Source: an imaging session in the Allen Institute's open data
# Layer 6 of visual cortex rings briefly at 3.5 Hz in a resting mouse, and the film helps decide when

Forty-one seconds into a film, the neurons that connect this mouse's visual cortex back to its thalamus begin to pulse together. Hundreds of cells brighten and dim three or four times in a second, then return to following the picture. When the film comes round again they often do the same, at the same moment and on nearly the same beat. On other showings the moment passes with barely a ripple. While the mouse is moving, the pulsing never appears.

This rhythm is the most striking feature of a session in which neurons with a reputation for being quiet had much to say. Every detected cell followed the film. A small group worked in opposition to the rest, movement turned some cells up and others down, and a few cells could be linked to branches just under the surface of the brain.

## The cells and the experiment

The thalamus relays signals from the eye to primary visual cortex, and corticothalamic neurons in layer 6 send a large projection back. Other work has shown that they excite thalamic relay cells directly and inhibit them through the thalamic reticular nucleus. They also recruit inhibitory cells that turn down the cortex above them (Olsen et al., 2012; Bortone et al., 2014). Silencing them during natural films weakens thalamic responses and makes relay cells fire more in bursts (Spacek et al., 2022).

Here the Ntsr1-Cre line, which marks these neurons, drove the calcium indicator jGCaMP8s in a five-month-old female mouse. Six planes of primary visual cortex, each 400 µm across, were imaged 14 times a second. Three planes, at nominal depths of 400, 445 and 485 µm, held 617 cell bodies. That is shallow for layer 6, so the cells' identity rests on the genetic label. Three more planes, at 25, 50 and 75 µm, held fine branches in layer 1. Activity is given as ΔF/F, the rise in fluorescence over baseline.

The mouse stood head-fixed on a wheel and watched films for 76 minutes with no task. Fifty-five clips played once each, and midway an 81-second film played 20 times. The mouse moved for 13 minutes in all, mostly early and mostly in slow, halting steps. The screen timing was sound: the population peaked about 0.1 s after a change of clip. The pictures themselves were not available, so nothing here says which visual features the cells prefer.

## At rest the population falls into a shared rhythm

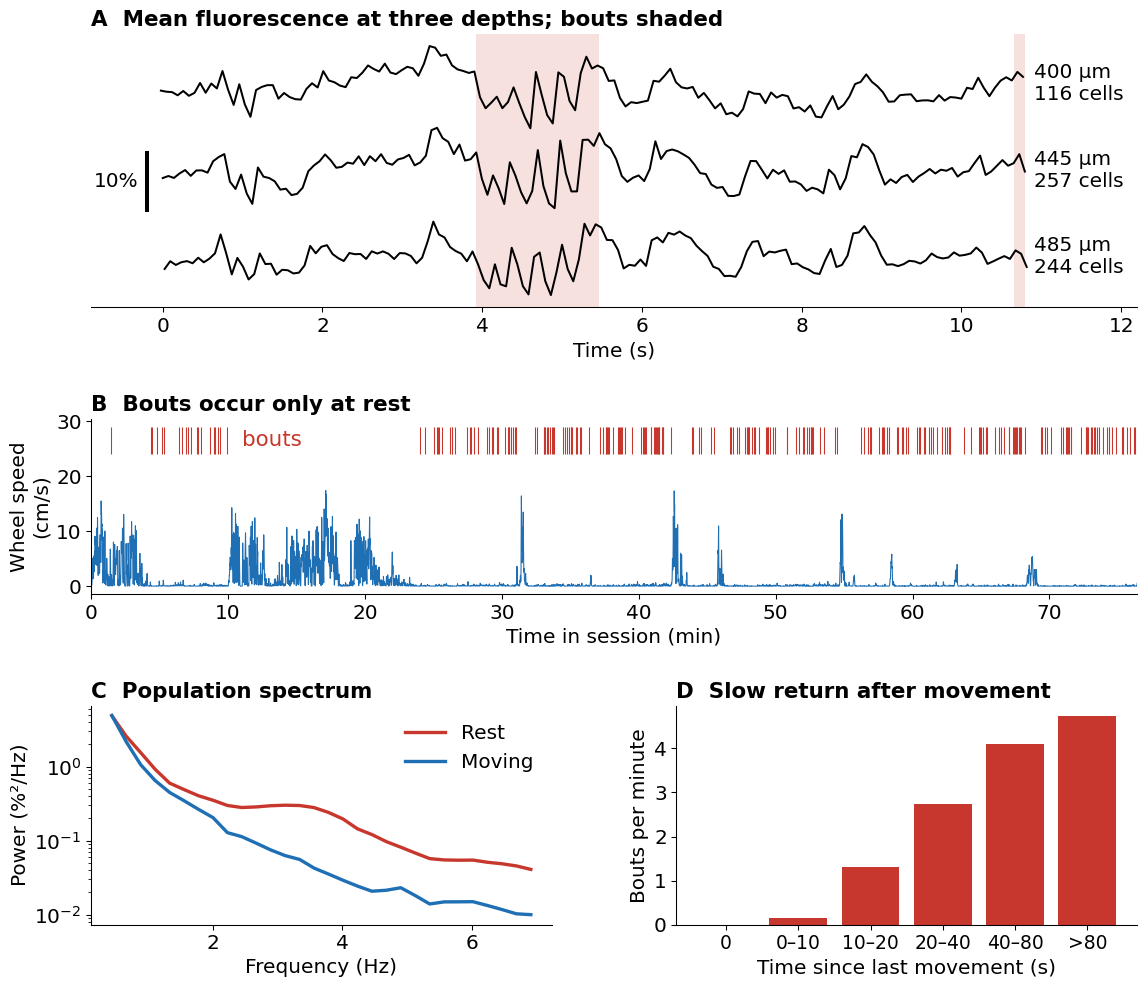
The population produced 242 bouts of rhythm, counted when its 2.5–5 Hz oscillation stayed large for at least three quarters of a second. The median bout lasted 1.1 s and ran at 3.5 Hz, and nine in ten fell between 3.0 and 4.1 Hz. Bouts came 3.8 times a minute at rest and filled 7.5% of resting time. The three depths rose and fell within a few milliseconds of one another.

Participation was broad. The glow of surrounding labelled fibres, called neuropil, pulsed almost as strongly as the cell bodies. After the usual correction for it, 88% of cells oscillated significantly with the population and none against it. With the surrounding signal subtracted in full, 48% still did, and 3% ran opposite. These figures describe participation over many bouts. A given cell need not fire on every beat.

A shaking brain is an unlikely source. Shaking should brighten some cells while dimming others, and the wheel was at its stillest during bouts, twitching 1% of the time against 7% in other rest. Nor was this a fast heartbeat masquerading as a slow wave. The microscope visits different cells at slightly different instants, and the phase advance between them independently gave 3.4 Hz.

The rhythm vanished during movement. Most movement came in the first 26 minutes, when bouts were scarcer even at rest, at 1.5 a minute against 4.5 later. Allowing for that, about 27 bouts would be expected during movement, and none occurred. Power near the bout frequency was almost six times lower. Stopping was not enough to bring the rhythm back. Bouts ran at 0.2 per minute in the first 10 s after movement, 1.3 at 10–20 s, 2.7 at 20–40 s and 4.7 after 80 s. Judging from about a dozen long pauses, the circuit needs 20 to 30 seconds to become half as ready to oscillate as it is in settled rest.

Electrode recordings have found a 3–5 Hz rhythm in mouse visual cortex that visual stimuli can evoke (Einstein et al., 2017) and have tied it to the thalamus, as a possible counterpart of human alpha (Nestvogel and McCormick, 2022). This is probably the same rhythm, seen in the return limb of the loop. The slow recovery would fit a fading of the neuromodulators that keep relay cells depolarised during arousal, after which those cells can fire rebound bursts. That mechanism is an inference, since neither thalamus nor pupil was measured. The dependence on state is also stricter here than in Einstein and colleagues' study, where the rhythm was about as likely at high and low arousal.

## Particular moments of the film set it off

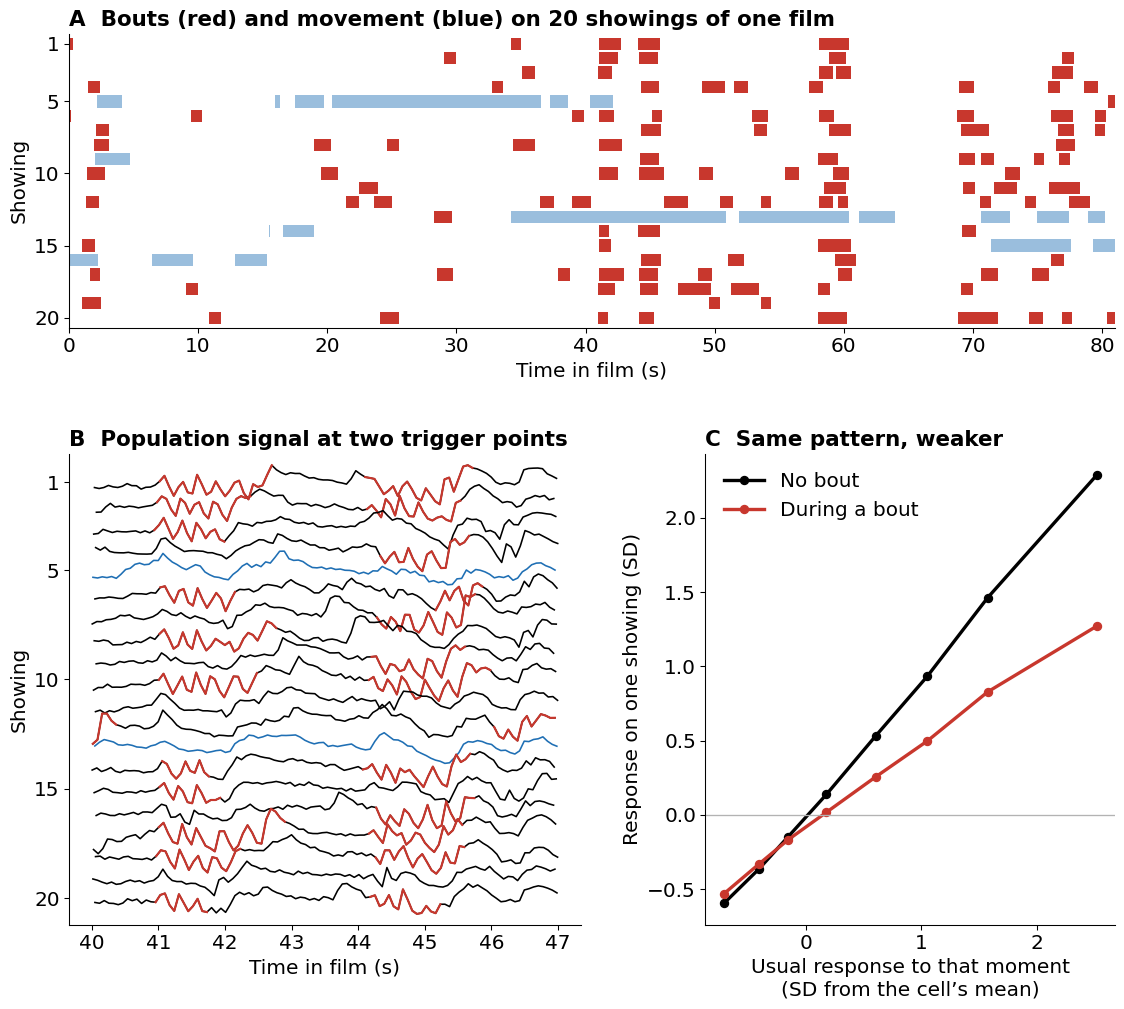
Bouts clustered at six short stretches of the repeated film, together a tenth of its length. Each stretch carried a bout on 8 to 15 of the 20 showings. The 15% of the film that was most prone to bouts on the other showings captured 57% of bout time on a held-out showing. None of 2,000 random time shifts produced such clustering.

The film could sometimes set the beat as well as the start. The 41-second trigger evoked a brief peak on every showing, and on 11 the population went on ringing. Their phases agreed at 0.98 at that peak, on a scale from 0 to 1, and still at 0.81 about three cycles later. This was the best case, and at three of the six triggers agreement was little better than chance. The same frames produced little or no oscillation on the remaining showings, including the two on which the mouse was moving (blue traces). Flicker in the film or stray light from the screen cannot by itself explain a response that comes and goes in this way.

Bouts tended to occupy dips in visual drive. For 79% of bouts, showings that had no bout were less active over that stretch of film than in the second before, against about half by chance (p = 0.003). A plausible mechanism is that withdrawal of excitation lets thalamic cells hyperpolarise and rebound, so that the loop rings. This is incomplete. Eight of the film's 11 sharpest drops rarely produced a bout, and the 41-second trigger had no net drop. Among resting showings, neither small wheel movements nor the activity of movement-sensitive cells in the preceding seconds predicted whether a trigger would work.

Similar oscillations can grow with familiarity over days (Kissinger et al., 2018), but here they did not grow with repetition. Three of the six triggers worked on the first showing, although the mouse may have seen the film on earlier days. The first ten showings held 60 bouts and the last ten held 57. In settled rest, the repeated film yielded 5.0 bouts a minute and the later, once-shown clips 4.8.

## A bout weakens the visual message by a third

Because the same moment of film sometimes carried a bout and sometimes did not, the cost of the rhythm can be measured with the stimulus held constant. During a bout, the pattern of activity across cells that belonged to that moment was 37% weaker on average, and nearly halved half a second in. The loss appeared on all 20 showings, and it was 35% with neuropil fully subtracted. Mean activity fell by 19%, so the synchronous pulses added up to less calcium signal than the steady activity they replaced.

The loss fell on the cells that the film was driving. The most strongly driven 2% dropped from 2.3 to 1.3 standard deviations above their mean, while undriven cells barely changed. Responses were at full strength until the bout began and had recovered within a second of its end, which argues against a longer lapse such as drowsy eye closure.

The content was degraded but not erased. Single patterns became less faithful, their correlation with the usual pattern falling from 0.64 to 0.46. They still identified the moment in the film to within a second 96% of the time, against 98% without a bout, but calcium lingering from before the bout flatters that test. With it discounted, the middle of a bout was placed correctly about 60% of the time, against about 90% for the same moments without one. Probably the silent phase of each cycle removes part of the time in which a cell can fire, while vision still helps select which cells fire in the remainder. Einstein and colleagues likewise found that the rhythm reduces cortical responses. Here the reduction reaches the cells that carry feedback to the thalamus.

## Every detected cell follows the film

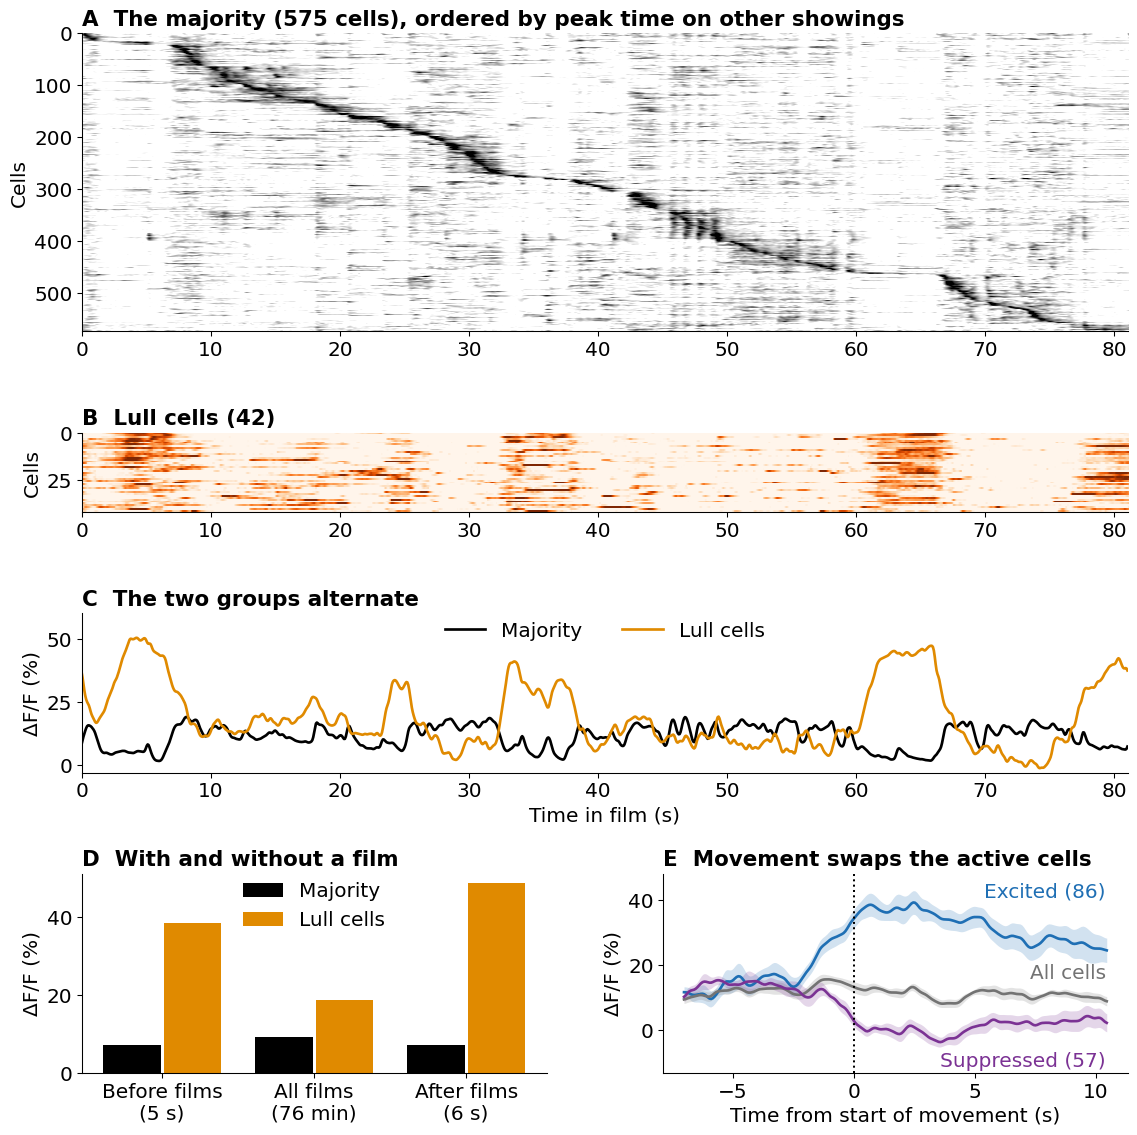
Corticothalamic neurons are known for low firing rates, and in rabbits many are silent and visually unresponsive (Stoelzel et al., 2017). No unresponsive cell turned up here. All 617 repeated their response to the film more closely than chance allows. For the median cell, two single showings correlated at 0.47, against a chance limit of about 0.03. The figure was still 0.42 after removing everything shared with the local neuropil and the population average. Cells that never fire are easily missed in such images, so this describes the visible population.

Each cell was selective, spending a median 7% of the film above half its peak. Neighbours within 50 µm were hardly more alike than cells over 200 µm apart, with response correlations of 0.06 and 0.05. Together the cells placed a held-out half second of film to within one second 98% of the time, where guessing gives 3%. Responses did not shrink over 20 showings, and population patterns were almost as similar 20 minutes apart (0.52) as on consecutive showings (0.54). A long, varied film probably gives narrowly tuned cells a chance to meet their preferred input. These cells could thus give the thalamus a detailed and stable account of the scene.

## A minority fills the lulls

Several passages of the film, some lasting five seconds, left most cells quiet. Forty-two cells, 7% of the total, became more active in these lulls. They are defined here by a correlation below −0.2 with the population's film response. In the quietest fifth of the film, the majority fell from 13% to 4% ΔF/F while these lull cells rose from 15% to 37%. They form one end of a continuum, with no clean gap between them and the rest.

Over-correcting for neuropil could manufacture such cells, but 36 of the 42 brightened during lulls in uncorrected fluorescence too. The trait carried over weakly to the once-shown clips. There, two thirds of lull cells still ran against the majority, compared with 4% of other cells, but their median correlation with it was only −0.04, against +0.23 for the others. A change of clip excited the majority and did not excite the lull cells.

They made up 15% of cells at 400 µm, 9% at 445 µm and 1% at 485 µm, which suggests a home at the top of the layer. That gradient is uncertain, because with full neuropil subtraction it flattened to 17%, 12% and 11%.

The few seconds without a film hint at what these cells do. Before the first clip, just after imaging began, they averaged 39% ΔF/F, twice their average during films, and the whole population's pattern resembled its pattern in the lulls (correlation 0.43). They were also high after the last clip, but the mouse began to move just then and movement-sensitive cells supplied most of that rise.

Visually suppressed corticothalamic neurons have been described before (Augustinaite and Kuhn, 2020). One explanation is that lull cells fire steadily by default and are held down by inhibition recruited when vision drives their neighbours. If so, the thalamus receives feedback even when the scene offers little. Their opposition does not extend to the fast rhythm: 83% of lull cells oscillated in step with the majority, or about half with neuropil fully subtracted, which suggests that the rhythm arrives through an input common to both.

## Movement changes which cells are active

Judged by its average, the population hardly noticed movement. Mean ΔF/F was about the same in movement and rest during the first 26 minutes and slightly higher in movement afterwards, 12% against 10%. This concealed two large, opposite changes in about a quarter of the cells.

In those first 26 minutes, 86 cells (14%) were clearly excited by movement and 57 (9%) clearly suppressed, with correlations beyond ±0.15. In the rest of the session, the excited cells rose from 12% to 33% ΔF/F when the mouse moved, and the suppressed cells fell from 13% to 1%. Both groups switched at all nine later starts from long rest, and the changes held when identical moments of film were compared. Across all cells, early and late sensitivity to movement correlated at 0.85. The population also placed moments of the film less well during movement, 81% of the time, perhaps partly because the eyes moved.

The excited cells began to rise one to two seconds before the wheel clearly turned, in step with the first small fidgets. Their sharp calcium transients doubled in rate, which a shift in focus would hardly produce. In suppressed cells such transients fell by only a quarter, so part of their dimming could reflect brain motion, which could not be measured directly. The two groups were intermingled. Lull cells were heavily over-represented among the excited cells: 45% of them were excited by movement, against 12% of the others.

Varied state dependence is known in this cell type (Augustinaite and Kuhn, 2020). Its stability over an hour suggests a property of each cell, perhaps its balance of neuromodulatory excitation and local inhibition. A moving mouse probably sends its thalamus a similar amount of feedback from a partly different set of neurons.

## Some cells reach layer 1, and mainly their large events show there

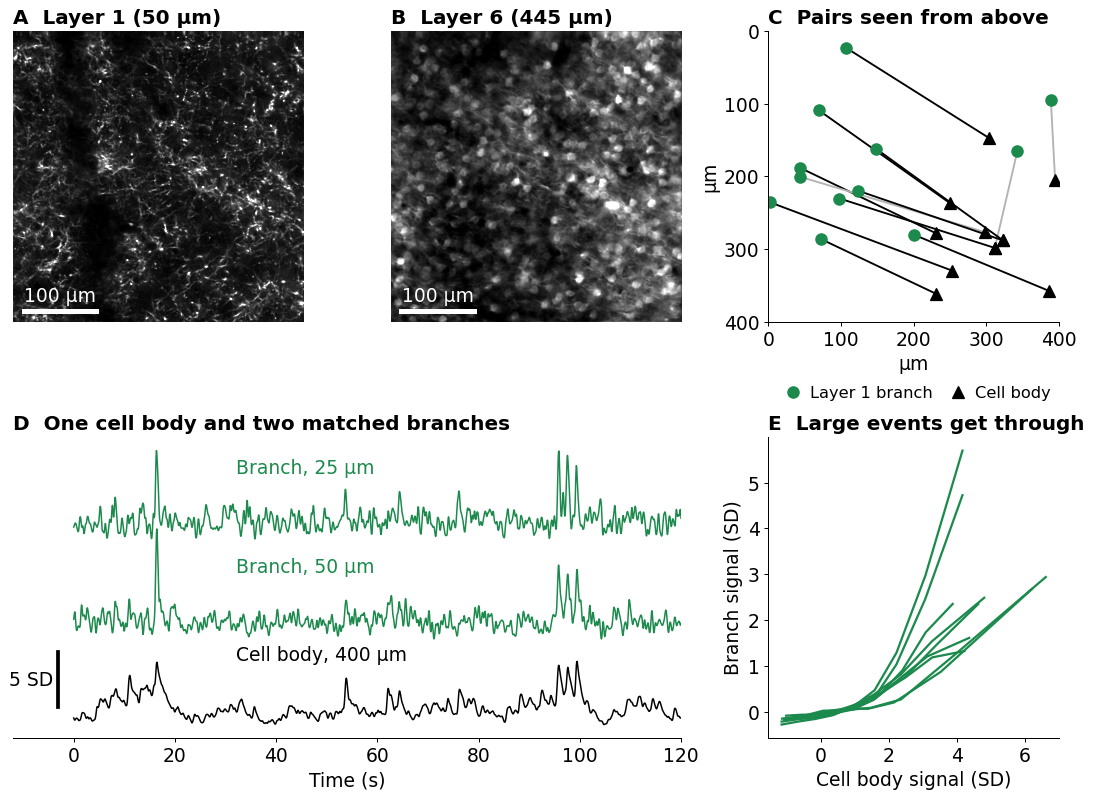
Most layer 6 apical dendrites end in the middle of the cortex, although some Ntsr1 cells extend to layer 1 (Olsen et al., 2012). In this mouse layer 1 held a dense mesh of labelled branches, presumably dendrites. Of 133 small patches sampled there, 12 shared their moment-to-moment fluctuations with one particular cell body, at least twice as strongly as with any other, once population-wide activity was set aside.

Geometry supports these matches. Nine of the 12 were displaced from their partner in the same direction and by about the same distance, roughly 210 µm. Parallel dendrites tilted about 30° to the microscope's axis would give this result. None of 20,000 random pairings agreed as well, and optical leakage between planes would produce no displacement. The nine patches belonged to eight cells, all in the upper two cell-body planes. Only a third of the patches could have had a parent within view, so eight is a lower bound.

The branches were not faithful copies of their cell bodies. They stayed nearly flat over the lower 90% of the cell body's activity and then climbed, with a slope a median five times steeper over the top 10%. All nine pairs bent this way. Probably single spikes fade along the thin apical dendrite while rapid trains invade its tip, although events might instead start in the branches, and the indicator's own nonlinearity could contribute.

Four of the eight parent cells were lull cells, where about one would be expected at those depths. The numbers are small, highly active cells may be easier to match, and only 7% of all layer 1 patches behaved like lull cells. Still, it invites a guess: that some of the cells that fill visual lulls are tall cells, sampling the long-range and neuromodulatory inputs of layer 1.

## What this session suggests

In this one mouse, the cells that feed back to the thalamus varied in three ways. The film determined which cells were active, down to a group that preferred the passages that left the others quiet. Movement turned some of them up and others down. Rest allowed particular moments of film to tip much of the population into a second of rhythm, during which the message lost a third of its strength and some of its precision. Whether layer 6 helps to generate that rhythm or only follows the thalamus cannot be told from imaging it alone. The triggers are repeatable enough that silencing these cells at a known moment of a film could settle the question.

